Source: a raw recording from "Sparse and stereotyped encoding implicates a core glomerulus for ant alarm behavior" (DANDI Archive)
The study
The authors image odour-evoked calcium in the antennal lobe, the first smell centre of the brain, of living clonal raider ants (Ooceraea biroi). They give alarm pheromones, general odorants or paraffin oil (control) to ask how alarm pheromones are represented across glomeruli and how alike this is between individuals.

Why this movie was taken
It is one of many single-odour trials, not chosen for what it shows. A worker (97-104 days adult; ObirOrco-QF2, 15xQUAS-GCaMP6s, ie1-DsRed) received 48% 4-methyl-3-heptanol, an ant alarm pheromone, from 2.3 to 7.3 s. GCaMP6s in olfactory sensory neuron axons brightens as calcium rises. Two-photon imaging of the right antennal lobe; up is lateral, right anterior, though the picture may be rotated or mirrored. Left: fluorescence. Right: rise over the first two volumes, black 0% or less to white +334%; falls are not shown. 40 volumes, about 1.2 s apart, 0 to 47.18 s; 0.385 µm per pixel. Each frame is a maximum projection of 8 of 33 planes (35-140 µm deep, 15 µm apart), so depths overlap and some tissue is skipped. Sideways shifts were corrected; bleaching and depth drift were not, and movement can make speckle, patches or bright edges on the right.

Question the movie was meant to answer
Does calcium in the antennal lobe change around the odour pulse, and if so where, when and for how long?

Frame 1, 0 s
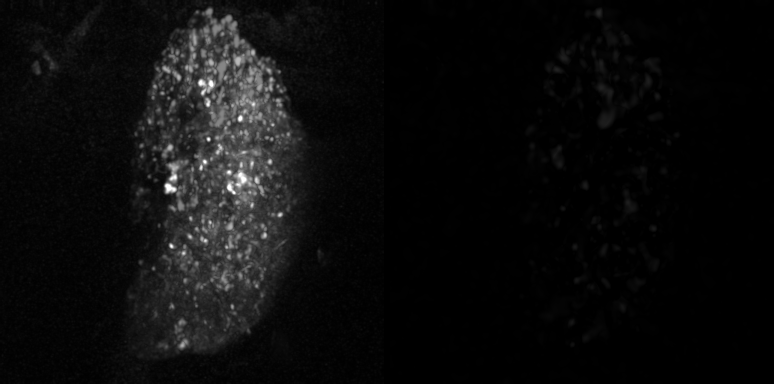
The antennal lobe is at rest, with the pheromone still about two seconds away. Axons of olfactory sensory neurons enter it from the antenna and sort by the odorant receptor they express, so axons sharing a receptor usually converge on one glomerulus, where they contact projection neurons and local interneurons. Clonal raider ants have roughly 500 glomeruli, an expansion linked to their chemical social life. The Orco driver puts GCaMP6s in the sensory axons, so this movie reports the input to the lobe rather than its output. When odour binds a receptor–Orco channel, the neuron depolarises, spikes travel to its terminals, and calcium entering there should brighten the matching glomerulus. The test is whether 4-methyl-3-heptanol recruits a few glomeruli or many.

The axon terminals already outline the whole elongated lobe with uneven resting fluorescence. Its brightest clusters probably reflect more indicator, denser axons or higher resting calcium, and do not by themselves mark odour responses. The rise map holds only faint, scattered patches, and because this volume is half of its own baseline, they show only small differences between the first two volumes: spontaneous firing, noise or slight movement. No glomerulus stands out as strongly active.

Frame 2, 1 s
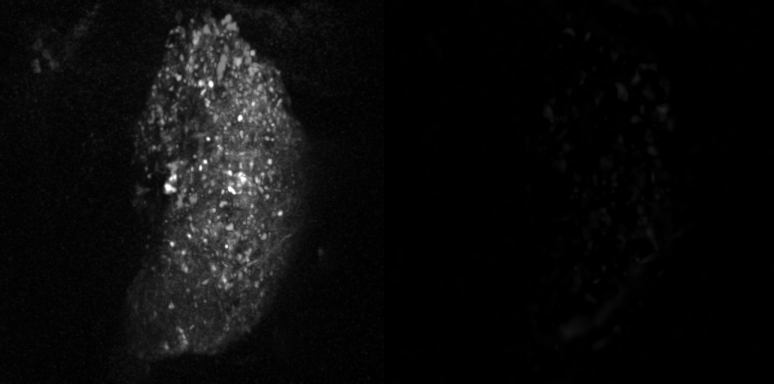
The sensory axons are still at rest, since the pheromone arrives about a second from now, and no glomerulus shows a convincing calcium rise. The brightest terminal clusters keep their places and roughly their brightness, which supports the earlier view that they reflect indicator level, axon density or steady resting calcium rather than bursts of firing.

Fine profiles between them do change. Near the lobe's narrow end, some small spots disappear while others sharpen, and a darker gap opens wider along one flank. Calcium alone would brighten or dim terminals without rearranging them, so the brain has probably shifted slightly in depth, bringing different terminals into the sampled planes.

The rise map's faint patches have moved, and a weak curved band now follows the lobe's edge, where movement would show most. Because this volume completes the baseline, local gains here partly mirror losses from the first. Spontaneous firing may contribute, but a real response must exceed this variation and persist in the same glomerulus.

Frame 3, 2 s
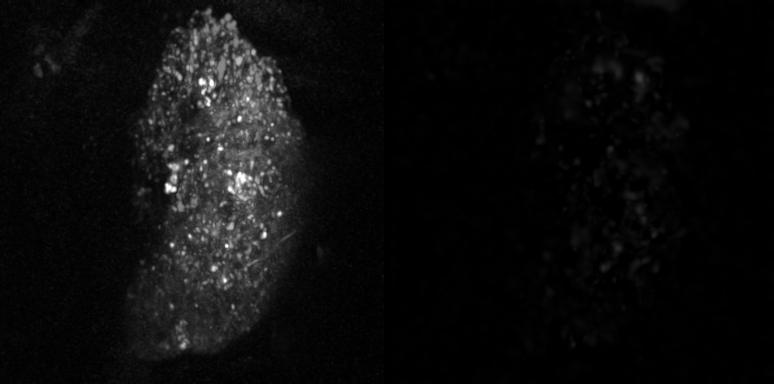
The sensory axons have reached the very start of the pheromone pulse: 40 volumes over 47.18 s place this one at about 2.4 s, just after the nominal onset at 2.3 s. Odour still has to reach the antenna, open receptor–Orco channels and raise GCaMP6s fluorescence, so little response is expected yet.

Two terminal groups look brighter. A cluster near the lobe's narrow end gains several bright profiles, and the central cluster broadens into a partial ring, perhaps axons around the rim of a glomerulus. Yet small profiles nearby appear, vanish and change shape, and the narrow end itself extends farther. Continued depth movement, bringing other terminals into the sampled planes, explains this rearrangement better than calcium alone.

The rise map, now measured against a baseline that excludes this volume, remains faint and scattered. An early calcium rise is possible in those two clusters, but only persistence would support it.

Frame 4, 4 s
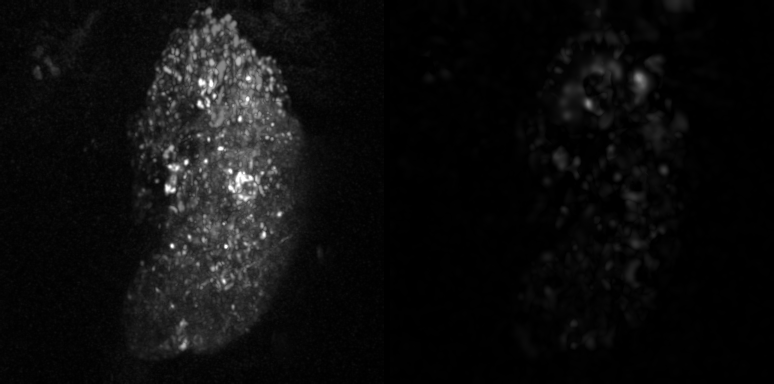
The sensory axons show no convincing odour response yet, although the pheromone has nominally been on for just over a second (this volume is near 3.6 s). One compact patch toward the lobe's narrow end, faint in the last volume, has grown in the same place to roughly half the rise map's range, and a smaller strong spot has appeared beside the nearby bright terminal cluster. Growth soon after onset could suggest receptor–Orco drive in a few glomeruli, but terminal profiles across the same region have rearranged since the baseline, and a paraffin oil trial in another ant shows patchy gains near its narrow end at this time too. Movement in depth is therefore the likelier cause.

A weaker, blurred ring surrounds that cluster, whose centre stays dark. Those terminals were already bright, so they may have gained little in percentage terms or even dimmed; overlapping depths or a depth shift could also shape the ring. Speckle has increased across the lobe.

The central cluster, suspected earlier, shows only weak gains. Most of the sampled lobe shows no strong rise, so no glomerulus can yet be called recruited.

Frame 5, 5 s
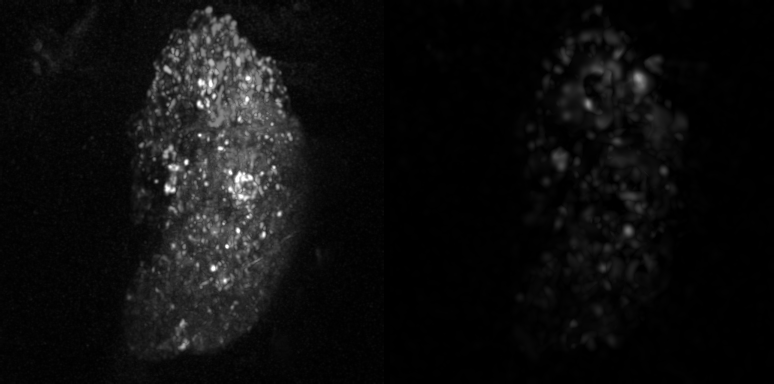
The sensory axons still show no clear odour response near 4.8 s, about halfway through the nominal pulse. The compact patch toward the narrow end stays in place at nearly the same strength and is slightly broader, and the small spot beside the bright cluster also persists. A plateau like this would fit steady receptor–Orco drive, but a brain that has moved and stayed at a new depth would produce it equally well, and the terminal pattern has indeed changed little since the last volume while differing from the baseline. Persistence therefore does not favour calcium over movement here.

The dark-centred ring also remains, as expected from the same lasting depth shift. A patch on the opposite flank strengthens modestly alongside it. One round spot newly appears mid-lobe, no larger than a single bright terminal profile, while small profiles along the edge and interior keep changing, so movement could explain it too. In a study of the same ant line with the same kind of imaging, the first five volumes served as baseline because responses were rarely detected before then [PMC11265976], so the absence of a clear response is not surprising.

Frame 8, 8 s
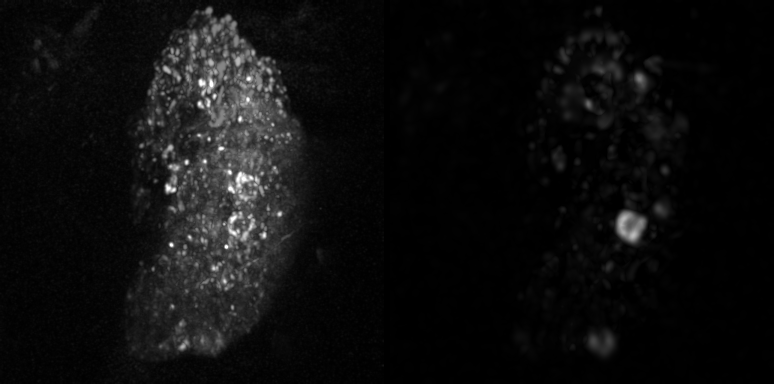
The sensory axons of one glomerulus now respond strongly, and late. Mid-lobe, just beyond the central cluster, a faint halo near 7.2 s, surrounding the round spot present since 4.8 s, becomes within one volume (about 8.4 s, after the nominal pulse end at 7.3 s) a compact ring bright in both raw fluorescence and the rise map. The surrounding terminals barely change, so this fits calcium entering one glomerulus's terminals far better than tissue movement. The ring probably reflects axons ending around the glomerular rim; in honeybees, sensory axon branches are mainly restricted to the outer parts of glomeruli [PMC4148592].

A weaker patch at the broad end builds across both volumes, and another, small one appears beside the ring in the same volume as the strong rise. Three places gaining calcium together fit a shared odour drive, though recruitment still looks sparse.

The lag probably means odour reached the antenna late: with a similar delivery system, redirecting air through the odour vial took about 3 s [PMC11265976]. A response to odour offset is possible but less likely. The narrow-end patch hardly changes or fades slightly while this ring appears, so it does not share the odour-linked timing.

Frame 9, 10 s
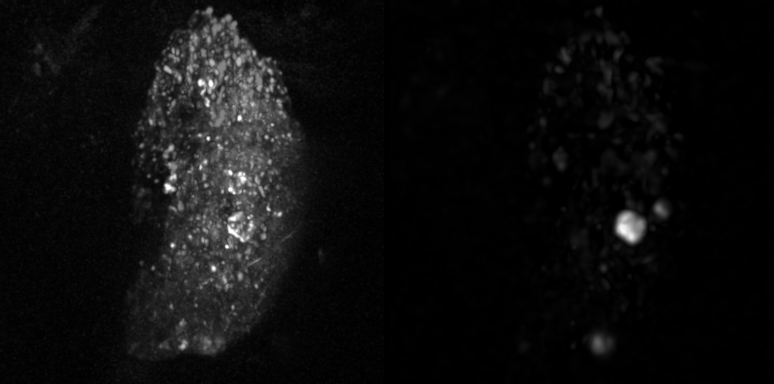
The responding glomerulus is still gaining calcium at about 9.6 s, more than two seconds after the nominal pulse end. Its outline stays nearly fixed while its rim brightens toward the top of the scale and its dim core largely fills in, leaving one darker seam. The overall gain fits continuing receptor–Orco drive; late odour arrival, slow clearance and slow GCaMP6s kinetics could all prolong the climb. The filled core is less certain, because terminal profiles across the lobe rearrange in this same volume, so a different depth slice through rim axons could cover the core without any spread of activity.

The small neighbour beside it also strengthens clearly, which makes it a likely second, weaker input, while the broad-end patch gains a little. Recruitment therefore still looks sparse.

Toward the narrow end, the compact patch and the dark-centred ring vanish together within one volume as profiles there rearrange. Such a shared, abrupt loss fits tissue moving in depth better than calcium decay, and argues against a response there.

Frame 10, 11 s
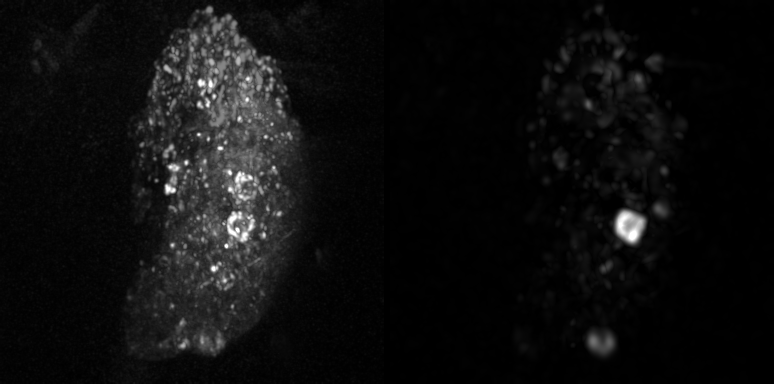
The strongly responding glomerulus keeps gaining calcium at about 10.8 s, some 3.5 s after the nominal pulse end, so its sensory terminals are nearing the peak of their response. Its outline stays put while the rim gains further, one stretch reaching the top of the scale, where any additional rise would be hidden. The core dims again within one volume as the terminal pattern elsewhere returns to its earlier form, so its brief filling was more likely a different depth slice than drive spreading through the terminals.

The small neighbour weakens a little over the same interval but stays well above its level before the response. Its input may already be adapting, but the depth shift could dim it too: the central cluster regains its ring shape in fluorescence with little rise, and faint patches return toward the narrow end. The broad-end patch, by contrast, keeps climbing in place, with a darker notch, which supports a second, slower input there. Strong recruitment remains sparse.

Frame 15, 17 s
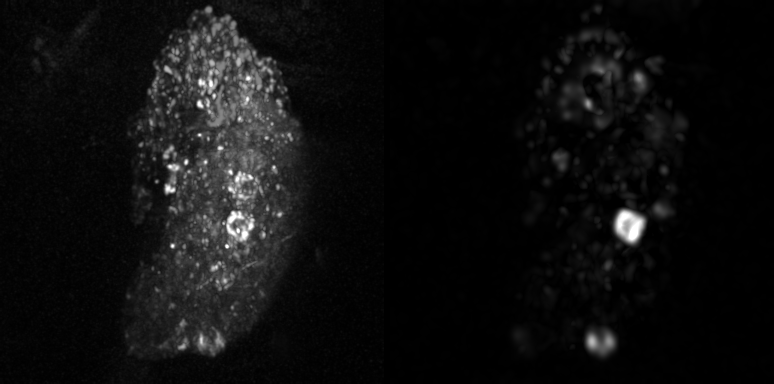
The strongly responding glomerulus has reached a sustained plateau, its sensory terminals holding high calcium at about 16.8 s, some 9.5 s after the nominal pulse end. Its outline and dimmer core keep their form while part of the rim sits at the top of the scale, where further gains would not show. GCaMP6s usually decays over a second or a few, so indicator kinetics alone are unlikely to sustain this. Odour lingering in the air or on the antenna, or prolonged firing of these neurons, probably maintains calcium entry, with little adaptation visible so far; in fruit flies too, calcium in sensory axon terminals stays high through long odour exposure even as antennal firing adapts [PMC6581506].

The broad-end patch climbs by nearly half over these five volumes, so this second input builds more slowly than the first. The small neighbour grows more diffuse but holds a steady, modest rise, consistent with a third, weak input.

Toward the narrow end, the dark-centred ring and nearby patches strengthen again, fluctuating together between volumes along with the lobe's edge. That shared behaviour again suggests depth movement, leaving strong recruitment sparse.

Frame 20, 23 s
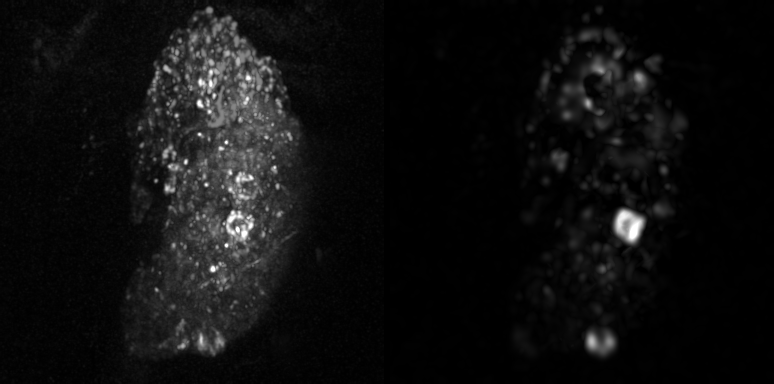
The strongly responding glomerulus still holds high calcium at about 23 s, nearly 16 s after the nominal pulse end, but its sensory terminals are probably starting to ease off, with its average rise about a tenth below the plateau. The outline is fixed and one side of the rim stays near the top of the scale, while the opposite side dims slightly. The broad-end patch is close to its maximum, reached a few volumes earlier, so the slower input has now levelled off too. Such slow decay fits input that outlasts the pulse, from lingering odour or prolonged firing, being only gradually withdrawn; bleaching or a small depth change could contribute to so slight a loss.

The small neighbour also eases, staying diffuse, in keeping with a weak input fading alongside the strong one.

Faint speckle gathers between the ring and the broad end, and a weak, broad haze appears across mid-lobe. Scattered fine profiles changing across the lobe suggest tissue drift more than newly recruited glomeruli, although weak spontaneous activity remains possible. Strong recruitment is still confined to one glomerulus, with modest companions.

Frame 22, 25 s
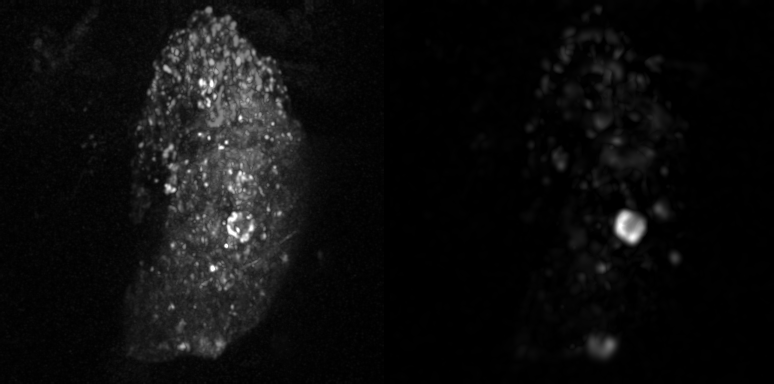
The sensory axons of the strongly responding glomerulus still hold high calcium at about 25 s, nearly 18 s after the nominal pulse end, even though the brain has probably just shifted in depth. Little changes until about 24 s; then, within one volume, the dark-centred ring and patches toward the narrow end fade together, while terminal profiles there rearrange and the central cluster loses its ring shape. Such a shared, abrupt loss resembles that at 10 s and fits movement better than many glomeruli losing calcium at once.

The responding glomerulus stays bright through the shift, which strengthens the case for real, prolonged input. Its brightest rim segment dims and its outline rounds, but a different slice through its terminals could produce both, so decay cannot be judged from this step.

The broad-end patch weakens in the same volume, so waning input and movement remain inseparable there. The small neighbour becomes slightly more compact, suggesting that its earlier fluctuations also partly reflected depth.

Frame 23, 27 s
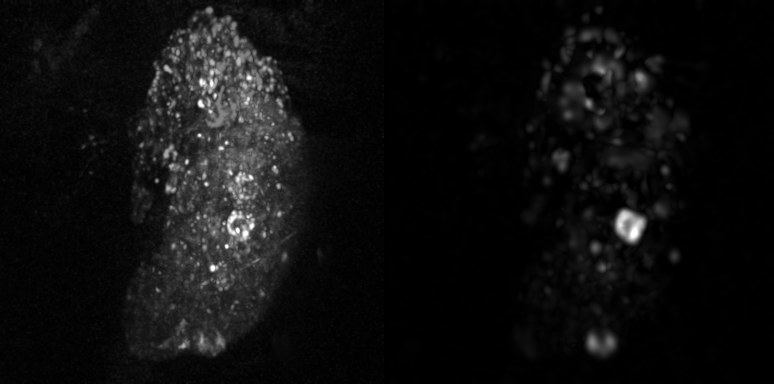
The strongly responding glomerulus still holds high calcium about 19 s after the nominal pulse end, and the brain has probably moved back toward its earlier depth. Within one volume, the dark-centred ring and scattered patches toward the narrow end reappear together as the terminal profiles there rearrange. The central cluster regains its ring shape too. This reversal supports reading the loss at 25 s as movement rather than many glomeruli losing calcium.

The responding glomerulus follows the same reversal: its outline becomes squarer, the dimmed rim segment returns to the top of the scale and the core darkens. With the depth now close to that of 23 s, the two can be compared, and its average rise is about a tenth lower. That supports the slow easing suspected then, whereas the change in shape at the last step was mostly a different slice. Lingering odour or prolonged firing, gradually withdrawn, remains the likely source.

The broad-end patch regains part of its strength with its notch clearer but stays below its 23 s level, consistent with a modest input that is also waning. The small neighbour turns dim and diffuse again, so part of its fluctuation tracks depth.

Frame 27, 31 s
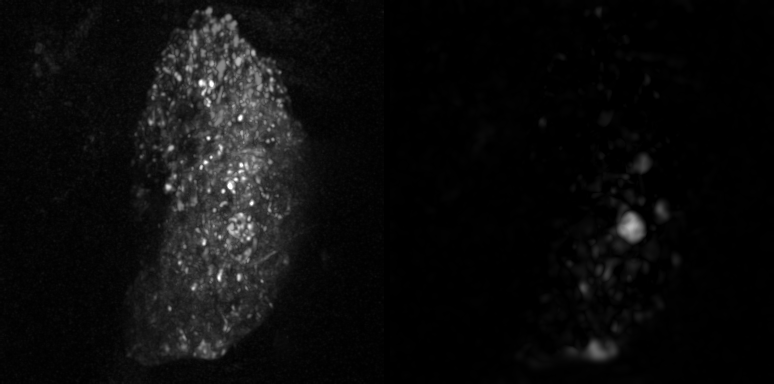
The strongly responding glomerulus still holds raised calcium nearly 24 s after the nominal pulse end, but its sensory terminals lose calcium slowly and steadily up to about 30 s. Over those volumes the square rim keeps its form and the narrow-end patches show no lasting change, so depth is nearly constant, yet the rise falls by about an eighth, and the broad-end patch fades somewhat faster. Within the next volume, the brain probably shifts in depth again: the narrow-end patches vanish together, the central cluster loses its ring in fluorescence, and the responding glomerulus becomes a rounder, filled, dimmer profile made of small spots. A new slice through its terminals explains this better than sudden calcium loss, though some of the slow decay is hidden within it.

The nearly blank narrow end suggests that tissue there is now close to its baseline depth. The small neighbour becomes compact and slightly brighter in this position, as at 10 s, so it may be a real, weak input best sampled at some depths. A patch appearing beside the central cluster is uncertain, because speckle increases toward the broad end and the patch there flattens along the lobe's edge, both signs of mismatch.

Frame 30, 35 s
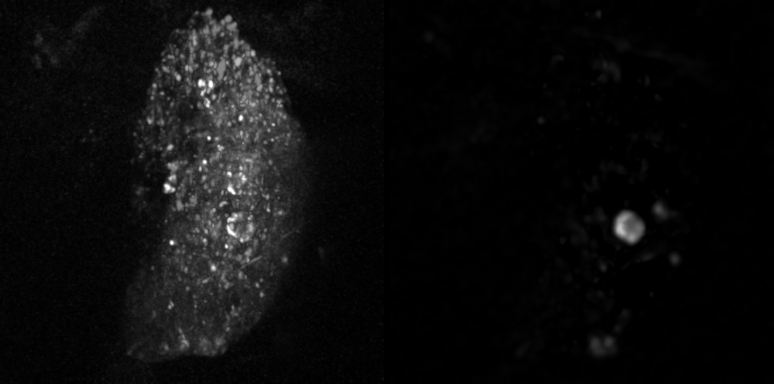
The sensory terminals of the strongly responding glomerulus still hold high calcium at about 35 s, nearly 28 s after the nominal pulse end, while the brain probably keeps shifting in depth. Their filled profile changes little at first, narrows at about 34 s as speckle flares toward the broad end, then within one volume becomes a rounded, dim-cored ring, clear in raw fluorescence too. Such a quick recovery argues that the narrowing was a different slice, not calcium loss. The rim now stays below its earlier peak, so slow decay is possible, but depth could also explain that.

The patch beside the central cluster vanishes along with the speckle, which supports movement over a newly recruited glomerulus. The broad-end patch shrinks into two dim spots in the same volume, leaving waning input and depth inseparable. The small neighbour stays in place through all these rearrangements, modestly strengthening the case for a real, weak input.

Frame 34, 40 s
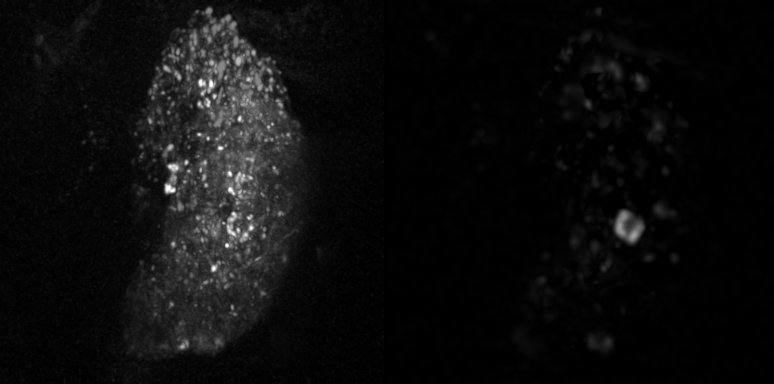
The sensory terminals of the strongly responding glomerulus still hold raised calcium at about 40 s, nearly 33 s after the nominal pulse end, but are clearly easing off. By about 36 s, the dark-centred ring and patches toward the narrow end reappear together, though only faintly, and the responding glomerulus becomes squarer. The brain has probably moved to an intermediate depth, closer to that sampled at 10 and 25 s than to the one held through most of 17 to 30 s.

The fairest comparison is therefore with 25 s: at a similar depth the responding glomerulus now shows only a little over half its earlier rise, and the broad-end patch and the small neighbour are weaker too. Gradual withdrawal of input, as lingering odour clears or prolonged firing wanes, would explain losses in all three; bleaching or imperfect depth matching could contribute, but the lobe as a whole has dimmed far less.

The small neighbour turns diffuse again. In the last volume, the responding glomerulus breaks into separate spots in raw fluorescence while its rise changes little, suggesting a further small shift rather than sudden calcium loss.

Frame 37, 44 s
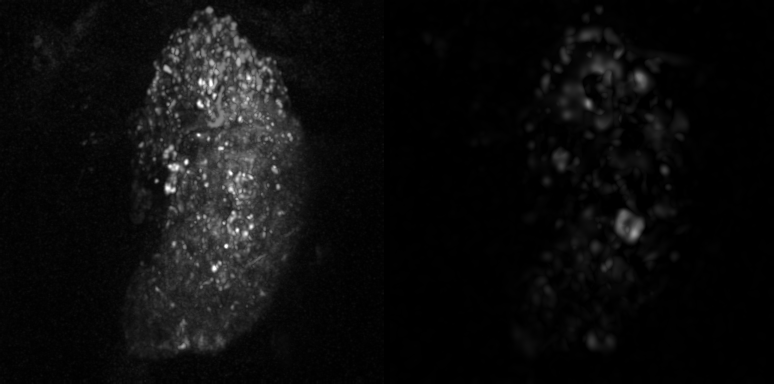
The sensory terminals of the responding glomerulus are probably still losing calcium slowly, yet remain clearly raised at about 44 s, some 36 s after the nominal pulse end. Their square outline and dim core stay fixed while most of the rim dims further and one corner stays brighter. Waning input from lingering odour or prolonged firing would explain this, though bleaching or a new slice could add to it: in raw fluorescence the terminals alternate between a ring and separate spots while the rise map changes little.

Toward the narrow end, the dark-centred ring, nearby patches and beads along the lobe's edge strengthen together over several volumes, as a curved profile emerges in raw fluorescence. The patch beside the bright cluster on one flank grows back with them. It was present from about 5 s, before the main response, through 30 s and was lost with the depth change at 31 s, so slow drift toward the depth of 17 to 30 s explains its return better than late activity.

The broad-end patch persists, faintly, and the small neighbour stays diffuse and weak, so the strong response remains confined to one glomerulus.

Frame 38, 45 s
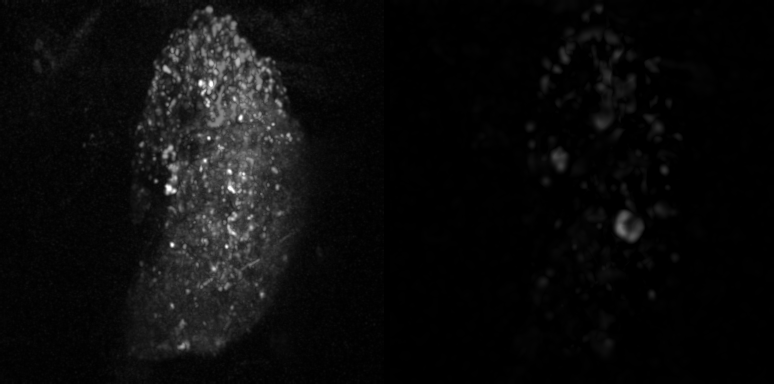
The sensory terminals of the responding glomerulus still hold raised calcium at about 45 s, more than 37 s after the nominal pulse end, while the brain has probably shifted in depth again. Within one volume, the dark-centred ring and most patches toward the narrow end vanish together as terminal profiles rearrange across the lobe, matching the shared losses at 10, 25 and 31 s. The responding glomerulus becomes rounder, its brightest corner fades and its core darkens, so this dimming probably mixes a new slice with the slow decline already under way; the decay cannot be measured from this step.

The broad-end patch almost disappears in the same volume, leaving waning input and movement inseparable there. The patch beside the bright flank cluster survives this shift. Because it was already present early in the pulse, before the main response, and sits among very bright neighbours that move with the tissue, depth mismatch remains a better explanation than odour-driven activity. The small neighbour turns slightly more compact, again tracking depth.

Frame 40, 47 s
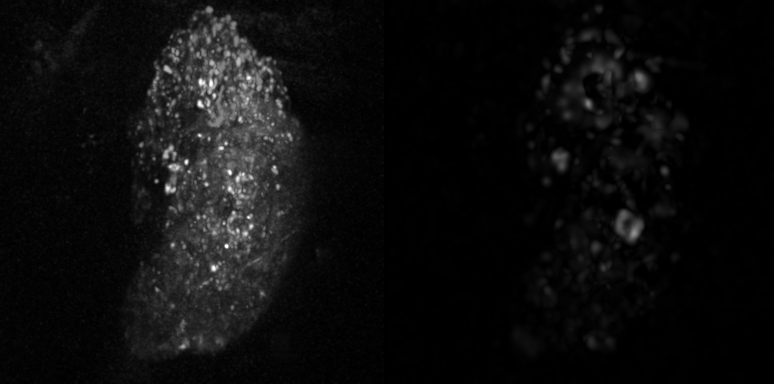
The sensory terminals of the responding glomerulus still hold raised calcium as the recording ends, about 40 s after the nominal pulse end, so their full recovery is never seen. Little changes until about 46 s. Then, within one volume, the dark-centred ring and patches toward the narrow end reappear together, while the glomerulus becomes square again and regains its bright corner. This reversal supports a depth shift at 45 s, so part of that step's dimming was probably a different slice. Even so, at a depth close to that of 17 to 30 s, the rise is now only about a third of its plateau, a much larger loss than the lobe's general dimming, so input has waned substantially; bleaching may contribute a little.

The patch beside the bright flank cluster holds through both shifts, but it preceded the main response and tells little about the odour. The broad end shows only faint, scattered gains, and the small neighbour is diffuse and nearly gone.

Overall, this trial supports one strong, late and prolonged input with two weaker companions that rose with it and faded sooner; skipped tissue could hide others.

